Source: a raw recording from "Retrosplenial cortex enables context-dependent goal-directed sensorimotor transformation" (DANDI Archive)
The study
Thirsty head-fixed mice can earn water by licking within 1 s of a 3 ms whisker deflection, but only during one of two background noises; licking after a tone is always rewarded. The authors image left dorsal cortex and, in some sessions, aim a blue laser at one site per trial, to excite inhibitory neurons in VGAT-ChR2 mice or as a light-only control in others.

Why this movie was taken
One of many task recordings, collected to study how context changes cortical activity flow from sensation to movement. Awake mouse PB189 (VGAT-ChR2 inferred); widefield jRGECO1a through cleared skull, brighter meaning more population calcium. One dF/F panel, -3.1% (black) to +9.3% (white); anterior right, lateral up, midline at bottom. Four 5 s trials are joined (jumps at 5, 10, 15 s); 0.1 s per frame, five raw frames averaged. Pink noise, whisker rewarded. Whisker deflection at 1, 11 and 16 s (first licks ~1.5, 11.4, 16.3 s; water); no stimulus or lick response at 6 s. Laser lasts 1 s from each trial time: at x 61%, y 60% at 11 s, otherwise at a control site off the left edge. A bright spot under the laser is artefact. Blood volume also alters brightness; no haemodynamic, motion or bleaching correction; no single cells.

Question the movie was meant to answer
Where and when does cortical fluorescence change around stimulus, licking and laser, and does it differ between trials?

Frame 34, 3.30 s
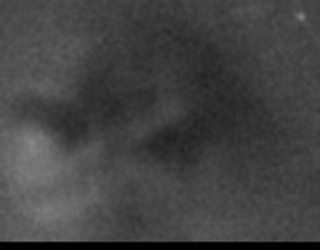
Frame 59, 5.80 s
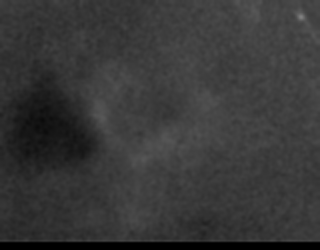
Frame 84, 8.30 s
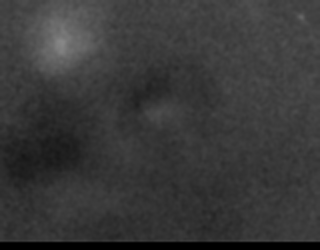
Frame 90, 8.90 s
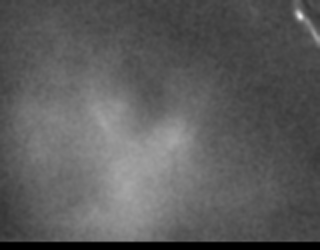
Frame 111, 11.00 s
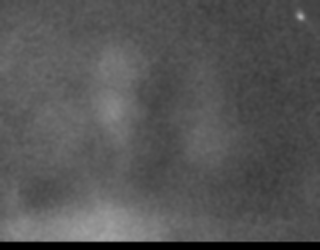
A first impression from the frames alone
The supposed laser-induced dip falls where cortex repeatedly dips by itself. A compact low patch appears here at 1.7 s during licking, as a deep round hole at 4.5 s without laser, at 8.5 s in the no-lick trial, and again near 14.2, 18.0 and 19.3 s. The dip at 11.3-11.9 s behind the on-target laser lies in nearly the same place. This cortex therefore seems prone to local pauses while its neighbours stay near baseline or active. Inference: it may be a locally synchronised barrel or body-map domain entering local down-states, or a site with strong blood-volume change. Either weakens the reading of the 11.5 s dip as remote inhibition, although the laser may have triggered or deepened an existing tendency.

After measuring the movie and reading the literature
Touch cortex dips unaided; one dip tracks laser
A patch of mouse touch cortex sometimes goes dark briefly without laser light on it, but it goes bright more often, and the single dark spell under the on-target laser ended in an unusually large brightening as the light ended, so the unaided dips are a caution and do not explain it away.

The question is whether cortex that darkens behind the on-target laser also darkens by itself. It does, less often and less consistently than the first reader thought. Of six quoted off-target times, three pass a fixed-site test, and only two, 4.5 s and 8.4 s, remain holes when the choice of surrounding tissue is varied; the hollow at 1.7 s is mostly cortex that stays moderate behind very active tissue. The maps shift between events.

This zone is not simply prone to pauses. In the same 20 s it brightened nine times beyond 1% and dipped three times, once under the laser. It follows whisker S1 (r 0.84). Dips recur in three of five other movies, and in one of two from this mouse; the one tdTomato movie is flat. I read this as ordinary two-signed ongoing activity. That it is neuronal, and that it would be a down-state, is untested: there was no electrode or blood correction.

Does it undo the laser reading? It is a fair caution but does not replace it. With one on-target trial, no test can settle cause. Against a laser effect: the fall during light is ordinary, matched by 14% of off-target windows, and shallower than the 4.5 s hole. My earlier argument from stable shape failed, since lick periods elsewhere are as stable. For a laser effect: fluorescence rose 4.3% just after the light ended, matched by under 1% of 160 overlapping windows, and none combined such a fall with such a rise. Two rewarded whisker trials with off-brain light did not fall. Over four laser movies the zone fell strongly in four of six on-target trials and one of ten control-light trials, but rebounded strongly in only two of six, both in this mouse; targets and trial types were mixed. Licking from 11.4 s could also have shaped the rise. I put a mainly laser-driven dip at about 65%.

Processing could have produced part of this. Subtracting each pixel's 25th percentile shifts apparent lows, so I removed each site's median. Clipping hides depth at 4.5 s. The laser's bright artefact does not make the dip: cutting it out of the surround leaves 8 of 9 frames low. Five-frame averaging cannot create a spatial hole, and splices were respected in the window test. Four joined trials are an excerpt, so rates cannot be generalised.

Nearest prior work, opened in passages: inactivation that spreads and rebounds (PMC6892606), and ongoing fluctuations that add to evoked activity (PMC6510533). The source reports averaged remote decreases under inhibition. What remains new is only this illustration in one clip.

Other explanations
Spontaneous or lick-related dip that happened to fall under the laser: about 30%. For: the fall is ordinary in size; licks began at 11.4 s, so the rise at 12.1 s could be late lick or reward activity. Against: 0 of 160 windows match fall plus rise; 0 of 2 control-light hits fell.
Fixed barrel or body-map domain with local down-states: about 8%. Against: footprints differ, 3 of 6 quoted times fail and 1 more is ring-dependent, and bright events outnumber dark.
Surround illusion: shown to explain 1.1-1.9 s and the first 0.3 s of the laser dip (zone still above baseline). It does not explain 11.9 s, when zone and whisker S1 are -1.6 and -1.5, or 4.5 and 8.4 s.
Blood or motion as main cause: about 10%. Reversals within 0.1-0.4 s are fast for blood, and 1 tdTomato mouse shows none, but it is another animal.
Baseline or display artefact: per-pixel baseline removed by median subtraction; clipping (0.36% of interior pixels) affects depth only.

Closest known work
Nearest for the laser dip: PMC6892606 (Li et al. 2019, opened by passages): electrically measured photoinhibition spreads about 1 mm or more beyond the light, then rebound excitation. Same logic; differs in spikes versus widefield calcium.
Nearest for the off-target dips: PMC6510533 (Shimaoka et al. 2019, opened by passages): ongoing widefield fluctuations add to evoked responses and cause much trial-to-trial variance; differs in visual task and bilateral recording.
PMC13313688 (source, opened by passages): averaged remote decreases; no single-trial dips found.
PMC7026117 (opened by passages): spontaneous depolarisations confined to limb or barrel cortex; bright events only.
PMC9876570 (opened by passages): deactivation around awake ripples, strongest in retrosplenial cortex.
PMC8457825 (opened by passages): heterogeneous off-target effects in monkey V1.
PMC12632314 (abstract only): induced, not spontaneous, OFF periods.
Left as new: only this single-clip illustration that both occur in overlapping cortex.

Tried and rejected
Withdrawn from my draft: (a) stable dip shape as evidence for the laser. At 0.6 s lag the laser dip's maps correlate 0.59, 0.69 and 0.84, but off-target lick periods reach 0.83 and 0.86 in this clip and 0.87 in the other PB189 clip. (b) The 0.9 s control-light dip of trial 1 as a close match: it vanishes with lateral or posterior surrounds; trial 4 likewise passes 9 of 9 only against its bright anterior half.
The 1.1 s longest run is a relative measure; I give it little weight.
First count of local minima (42 frames) was inflated by pixel baselines and bright surrounds; replaced.
Other on-target trials (change during light / offset step): PB189 -2.9/+4.3 (this one), -3.0/+5.1 (27,17), +4.6/+0.1 (94,46); PB185 -5.8/-0.7; PB187 -5.6/+0.8 and +2.4/0.0. Control light ranged -2.7 to +6.4 and -0.8 to +1.4. No general rule follows. A check was an empty script. The 160 windows overlap and are not independent.

